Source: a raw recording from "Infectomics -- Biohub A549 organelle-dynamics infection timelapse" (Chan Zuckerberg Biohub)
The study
Live A549 human lung adenocarcinoma cells carrying a fluorescent organelle reporter are imaged in 3D over time on Mantis, a combined label-free and light-sheet microscope, either uninfected or after Zika or dengue virus infection. With this marker, the conditions filmed are uninfected control and dengue, 12 fields each.

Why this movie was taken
It is one field of many, from dengue well A2 (MOI 5), in a collection recording organelles during infection; it was not chosen for what it shows. Top panel: TOMM20 (mitochondria, green), a light-sheet projection that may not span the whole cell depth, shown at gamma 0.7 with fixed contrast; the brightest parts can saturate. Bottom panel: label-free phase of the same field, one plane. A viral sensor (magenta) is listed, but this well shows only background there, so no channel reports which cells are infected. There are 33 frames, 24.9 min apart, from 5 to 18.3 h after infection (taking the archive's 'hours post perturbation' as the first frame); 0.168 µm per pixel. Bleaching, drift and focus are uncorrected. Fields of one well may overlap, so they are not independent replicates.

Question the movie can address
What, if anything, happens to the mitochondria and to the cells' shape and number over these hours in a dengue-exposed well?

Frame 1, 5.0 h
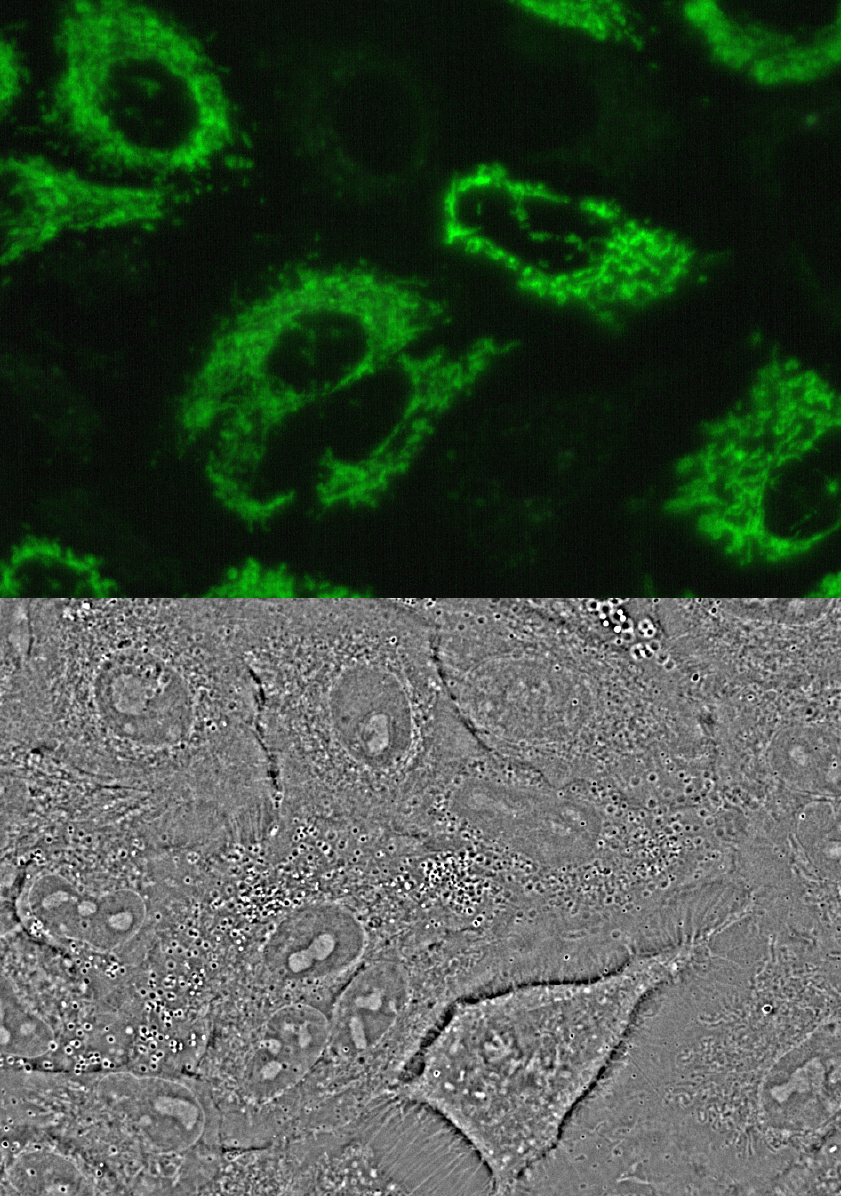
These A549 lung carcinoma cells carry a reporter on TOMM20, a receptor of the outer-membrane pore through which mitochondria import most of their proteins. The reporter outlines a network that fission, fusion and transport along microtubules continually reshape. Dengue replicates on ER membranes, which contact mitochondria. In other work its proteins have been linked both to elongation, by suppressing fission, and to fragmentation, by cleaving mitofusins. The movie can test whether either change, or cell loss, appears here, although no signal identifies infected cells.

At 5 h, when viral translation and early replication would probably be under way, the layer looks largely healthy: cells are spread and in contact, with smooth nuclei and distinct nucleoli. Reporter-bright cells hold dense mitochondria around the nucleus, thinning into filaments and short rods outward. Near-dark neighbours have intact nuclei, so they probably express little reporter rather than lack mitochondria. One bright cell already has thicker, clumpier mitochondria; stress, infection or high TOMM20 expression could explain this. Many cells contain refractile granules, probably lipid droplets or other vesicles.

One reporter-dim, angular cell has drawn in its edges, leaving retraction fibres attached to the substrate. Irregular dense material at its centre, without a clear nuclear outline, suggests early mitosis, though stress-driven contraction remains possible.

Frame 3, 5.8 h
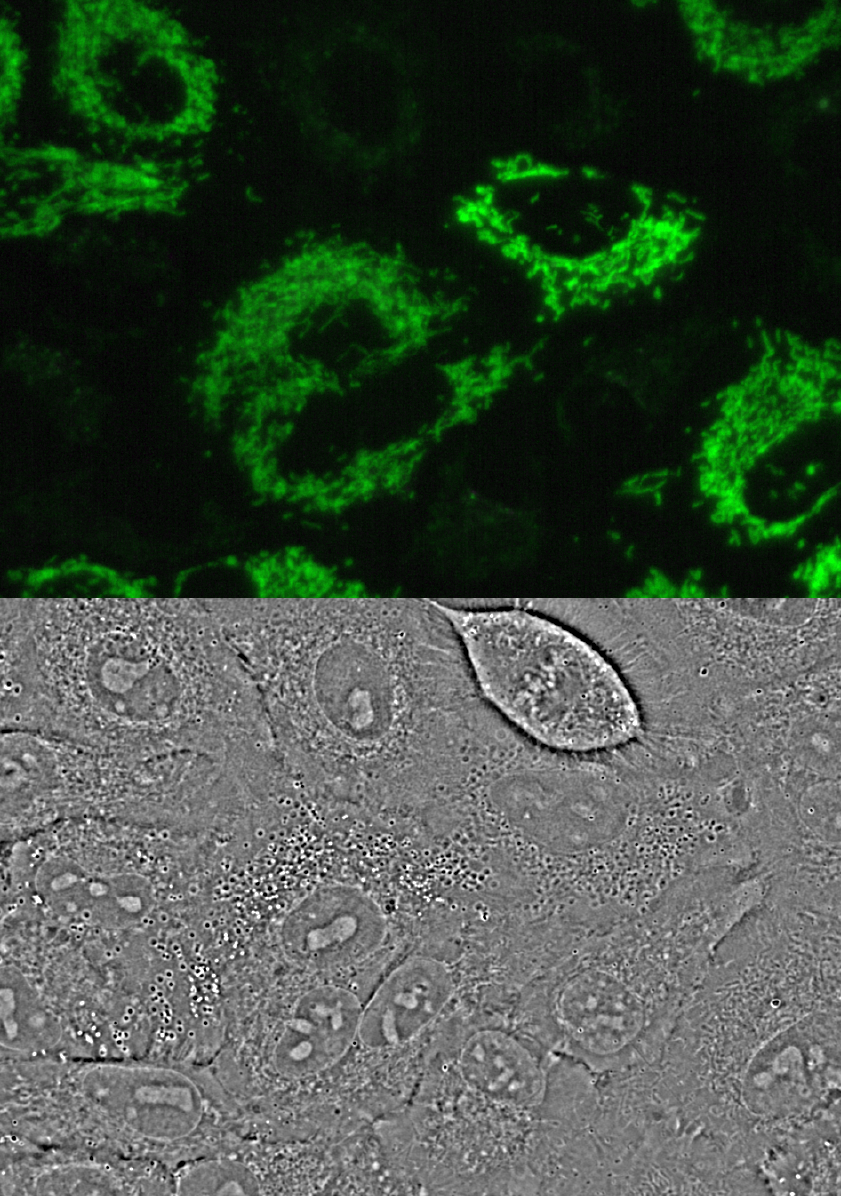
The contracted cell was in mitosis. By 5.4 h it has split into two angular daughters, and by 5.8 h both have flattened back into the layer, each with a clear nuclear outline and several small nucleoli, as expected when nucleoli reassemble in early G1. This outcome argues against the stress-driven contraction suggested earlier.

A second reporter-dim cell, above the brightest one, was still flat at 5.4 h but has since drawn into a spindle shape on retraction fibres. Its mottled nucleus has given way to irregular central material, so it is probably entering mitosis too. The field is therefore still proliferating, with no visible cell loss.

In the brightest cell, the clumps now resolve into thick, short rods, while a small mitochondrial cluster appears in the periphery beside the right-hand bright cell, probably carried there along microtubules. Other networks keep their filaments. Detail sharpened in most cells, so changing focus could mimic the apparent separation, and dengue-driven fragmentation is not established.

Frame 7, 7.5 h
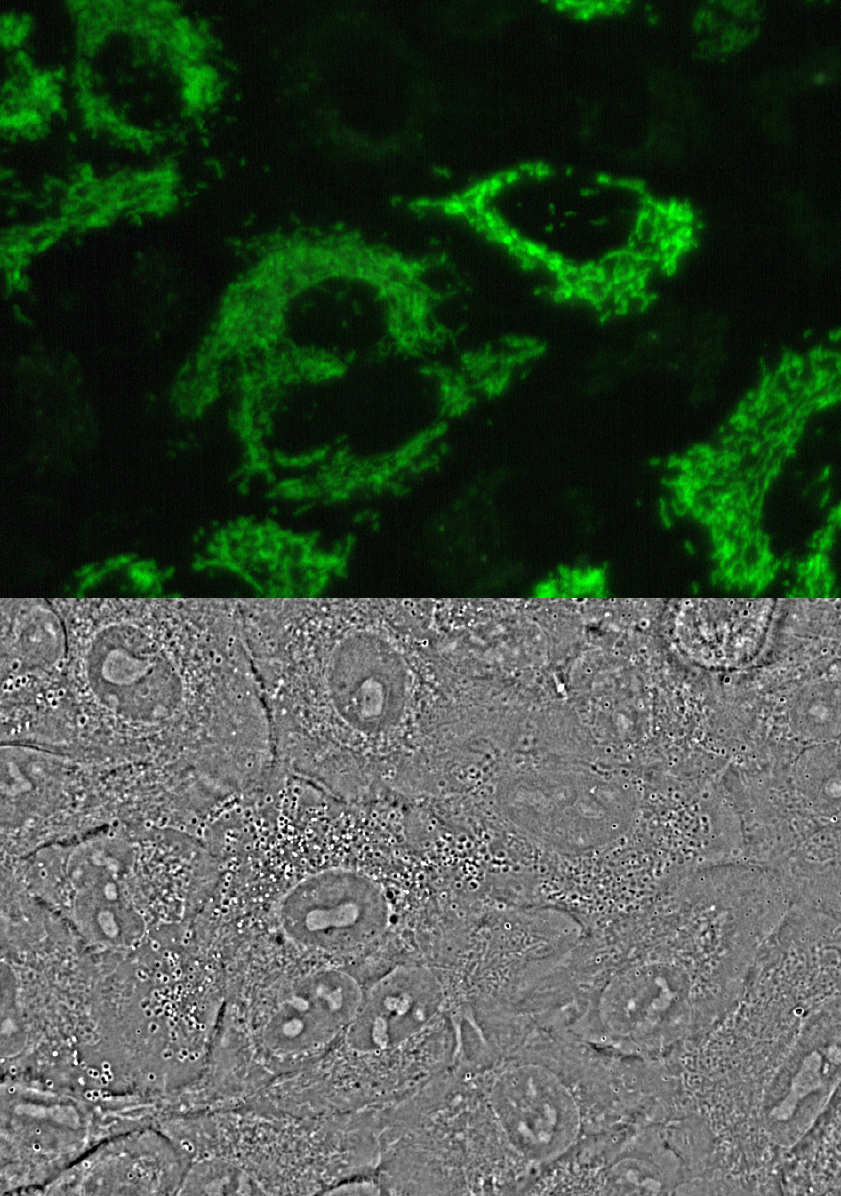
The second contracted cell was indeed in mitosis: it has split into two ruffled, rounded daughters by 6.2 h, and both have flattened into the layer by 6.7 h. The first pair of daughters has moved apart, and their many small nucleoli now look fewer and larger, as expected when nucleoli coalesce during G1. A third cell has rounded at the upper edge since 7.1 h. It is probably the TOMM20-bright cell that lay there flat, entering mitosis; rounding would lift mitochondria out of the imaged depth and dim its signal. Its fate is not yet known.

In the right-hand bright cell, the peripheral cluster joins a mitochondria-filled extension at 6.2 h, which is gone by 7.1 h. Long, roughly parallel filaments now run through its network, probably along microtubules. The brightest cell keeps thick, short rods, but they blur and re-resolve together with neighbouring networks, so focus explains much of their changing separation. Cell division continues, with neither layer-wide fragmentation nor clear cell death.

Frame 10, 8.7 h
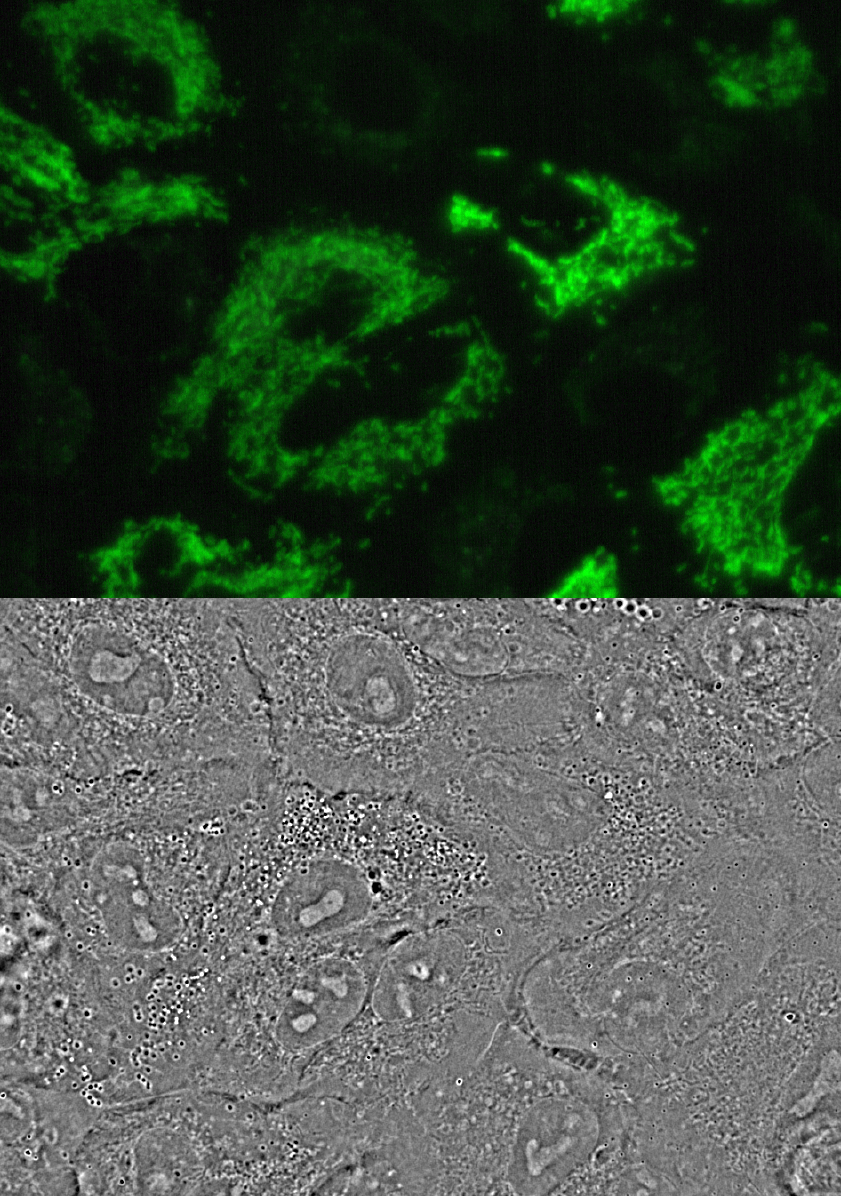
The cell that rounded at the upper edge has probably completed mitosis. By 7.9 h it is a compact oval with TOMM20-labelled mitochondria encircling its centre, and by 8.7 h it has flattened, with a speckled nucleus like those of the earlier new daughters. Cytokinesis and a sister are not visible; the sister may lie beyond the field.

The brightest cell polarises its mitochondria. Its perinuclear ring persists through 8.3 h, then opens by 8.7 h, leaving a cluster in the tapered end while most of the network gathers on the opposite side of the nucleus. The nucleus has shifted toward that cluster, so nuclear movement and microtubule transport probably both contribute. Its thick rods separate at 8.3 h and merge again at 8.7 h as focus softens, so this is not clear fusion.

A reporter-dim cell has gathered its border into a ruffled rim, probably through actin-driven edge remodelling. Refractile bodies at the left edge could belong to a rounding or dying cell. Elsewhere networks persist, with no clear dengue effect.

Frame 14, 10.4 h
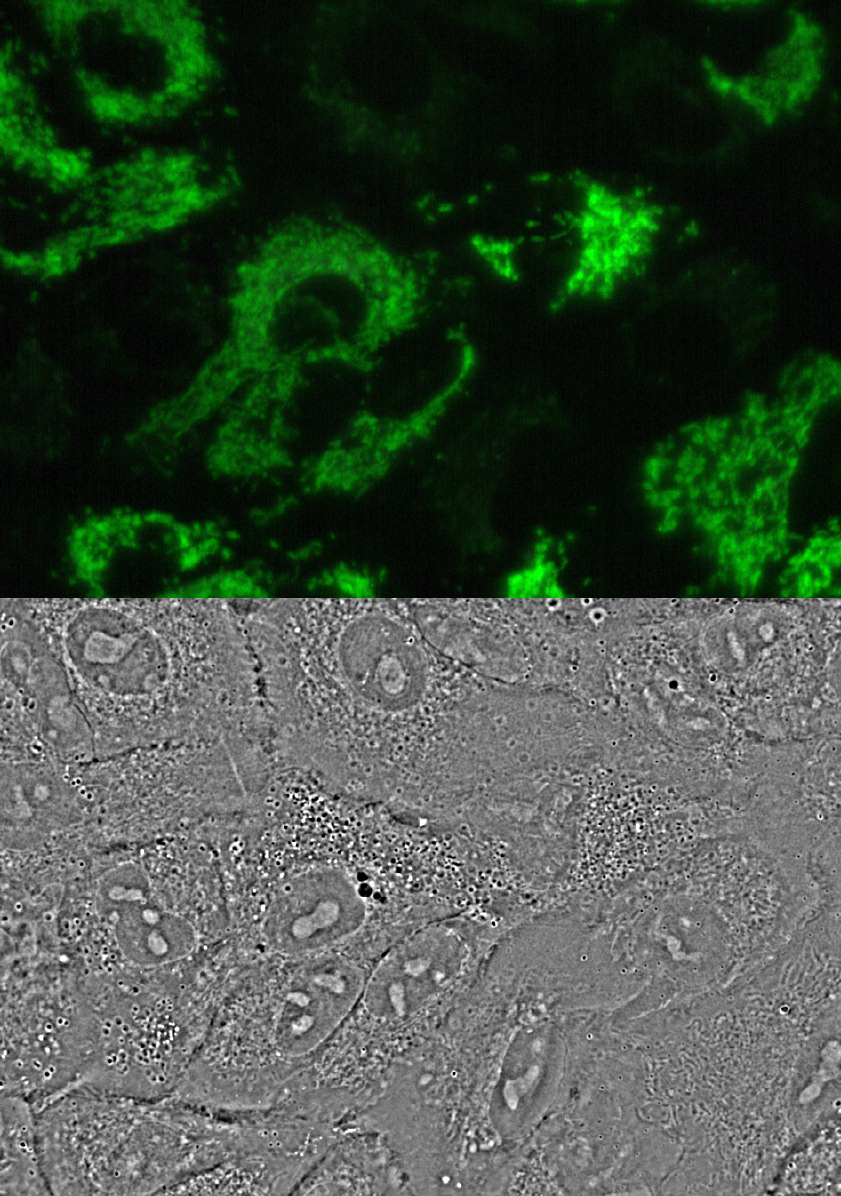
The brightest cell draws its mitochondria to one side of the nucleus. At 9.2 h an arm bridges the main network to the tapered end, but it has parted by 9.6 h, and from 10.0 h most TOMM20 lies in a compact juxtanuclear mass with short rods radiating from it. Refractile granules gather in the same place, so the cell is probably concentrating several organelles, perhaps by dynein transport toward the centrosome. Cell-shape change could contribute; dengue or stress could also cause this, but it remains one cell's behaviour.

The ruffled rim of the reporter-dim cell was probably its retracting rear: its nucleus has moved about 12 µm away, and the rim is gone. The lower cell's nucleus has narrowed and moved a similar distance, consistent with migration.

In the cell that rounded at the upper edge, nuclear speckles have given way to a few larger nucleoli, supporting mitotic exit. A rounded body at the left edge peaks at 9.2 h and is gone by 9.6 h; its identity is uncertain. Elsewhere networks persist, with no new division or definite death.

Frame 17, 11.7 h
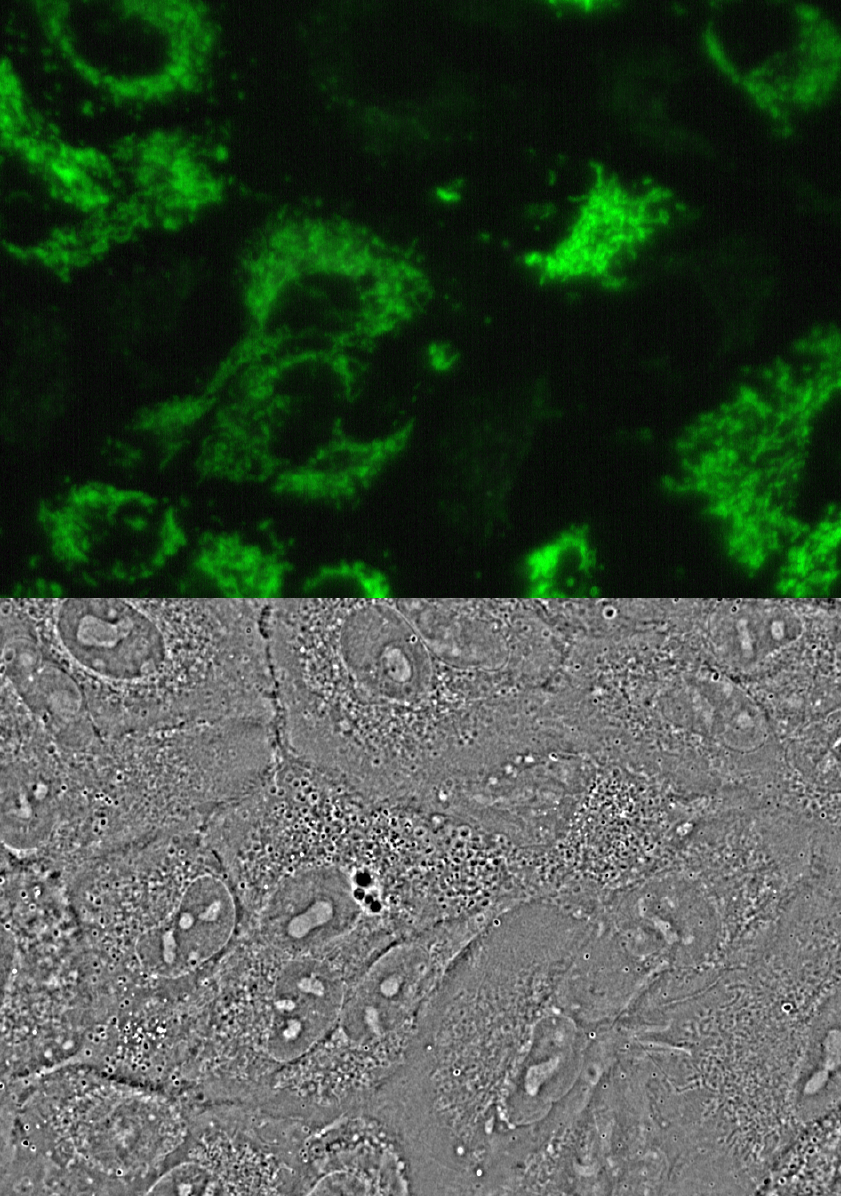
The brightest cell continues to gather its mitochondria beside the nucleus. An arm of rods reaches around the nucleus at 10.8 h and separates into distinct pieces at 11.2 h. By 11.7 h most of the tapered-end TOMM20 signal is gone and the juxtanuclear mass has broadened toward it, leaving one small outlying cluster. Inward transport probably returned much of this population, although some could have left the imaged depth.

The small central cell shows a related redistribution: its long mitochondrial strand thins at 10.8 h, then parts by 11.2 h, stranding a cluster that persists. Its tapered process remains visible, so whole-cell retraction alone does not explain the gap; local fission or withdrawal along microtubules could.

Fine spikes appear between the lower cell and the right-hand bright cell at 11.2 h, as the latter's network draws back. They are probably retraction fibres. Other cells keep networks and intact nuclei, with no new division or definite death, so a layer-wide dengue effect remains unsupported.

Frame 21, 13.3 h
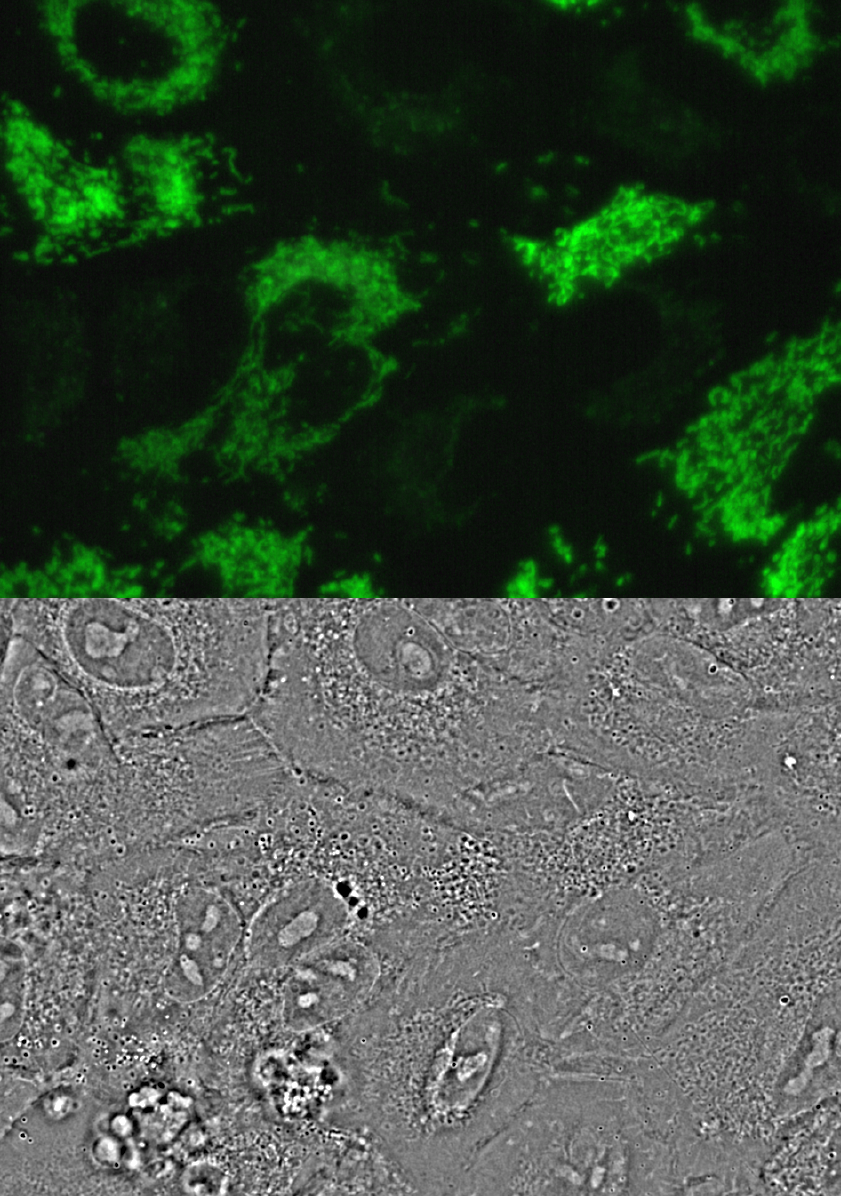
Two neighbouring cells die, probably by apoptosis: the first definite cell loss in this field. The first is the small central cell whose mitochondrial strand had parted by 11.2 h, so that rearrangement came less than an hour before it visibly died. At 11.7 h it still has a smooth nucleus and nucleoli. By 12.1 h its edge is blebbing, by 12.5 h blebs cover it, and it then shrinks into a compact cluster. Such blebbing usually reflects caspase-driven actomyosin contraction. The second, at the lower left, keeps its ring of mitochondria through 12.5 h, contracts by 12.9 h and is a blebbing cluster by 13.3 h, its TOMM20 ring gone.

The first cell's own mitochondria, still a dense band beside its nucleus at 12.1 h, are beaded among the blebs by 12.5 h and only traces by 12.9 h. This suggests fragmentation during death, though rounding could lift signal out of the imaged depth. The neighbour it touched survives: its nucleus shifts into the vacated space with its own mitochondria arched around it.

Dengue could contribute, although in other work infected A549 cells showed increased cleaved caspase-3 only at 48 h (PMC7766445); light damage or ordinary culture death also fit. Surviving networks persist, and the brightest cell resolves into thick, interwoven rods.

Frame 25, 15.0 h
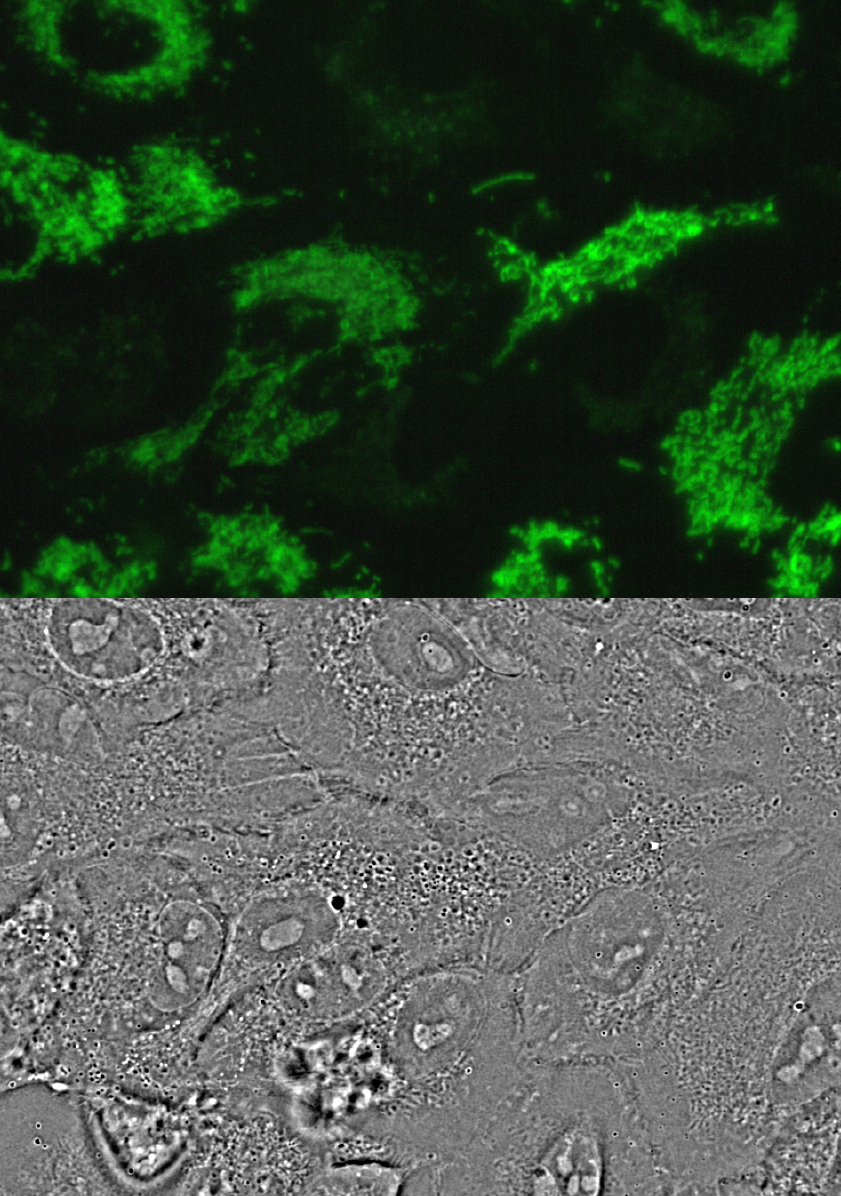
The brightest cell has begun spreading its mitochondria outward again, so the juxtanuclear gathering is reversible. The TOMM20 mass lengthens only slowly through 14.1 h; a lower strand extends by 14.6 h, and by 15.0 h mitochondria run into a long process at the opposite end too. Plus-end-directed microtubule transport could do this, with the cell's own elongation helping. An isolated filament about 10 µm long, visible from 14.6 h along the far side of the nucleus, probably belongs to this cell and argues against complete fragmentation.

The lower cell, whose nucleus had narrowed inside a refractile rim, re-flattens by 14.6 h and its nucleus rounds out, so it was probably migrating or transiently contracted, not dying. A bottom-edge cell now shows a similar narrowing, and a second one there draws in its border at 15.0 h. The first dead cell remains as a blebbed cluster. At the second, blebs give way by 14.6 h to a smooth-edged, contracted body, either its remains or a neighbour.

Fibres span the upper-left cell border as it retracts. Most networks persist, leaving dengue's role unresolved.

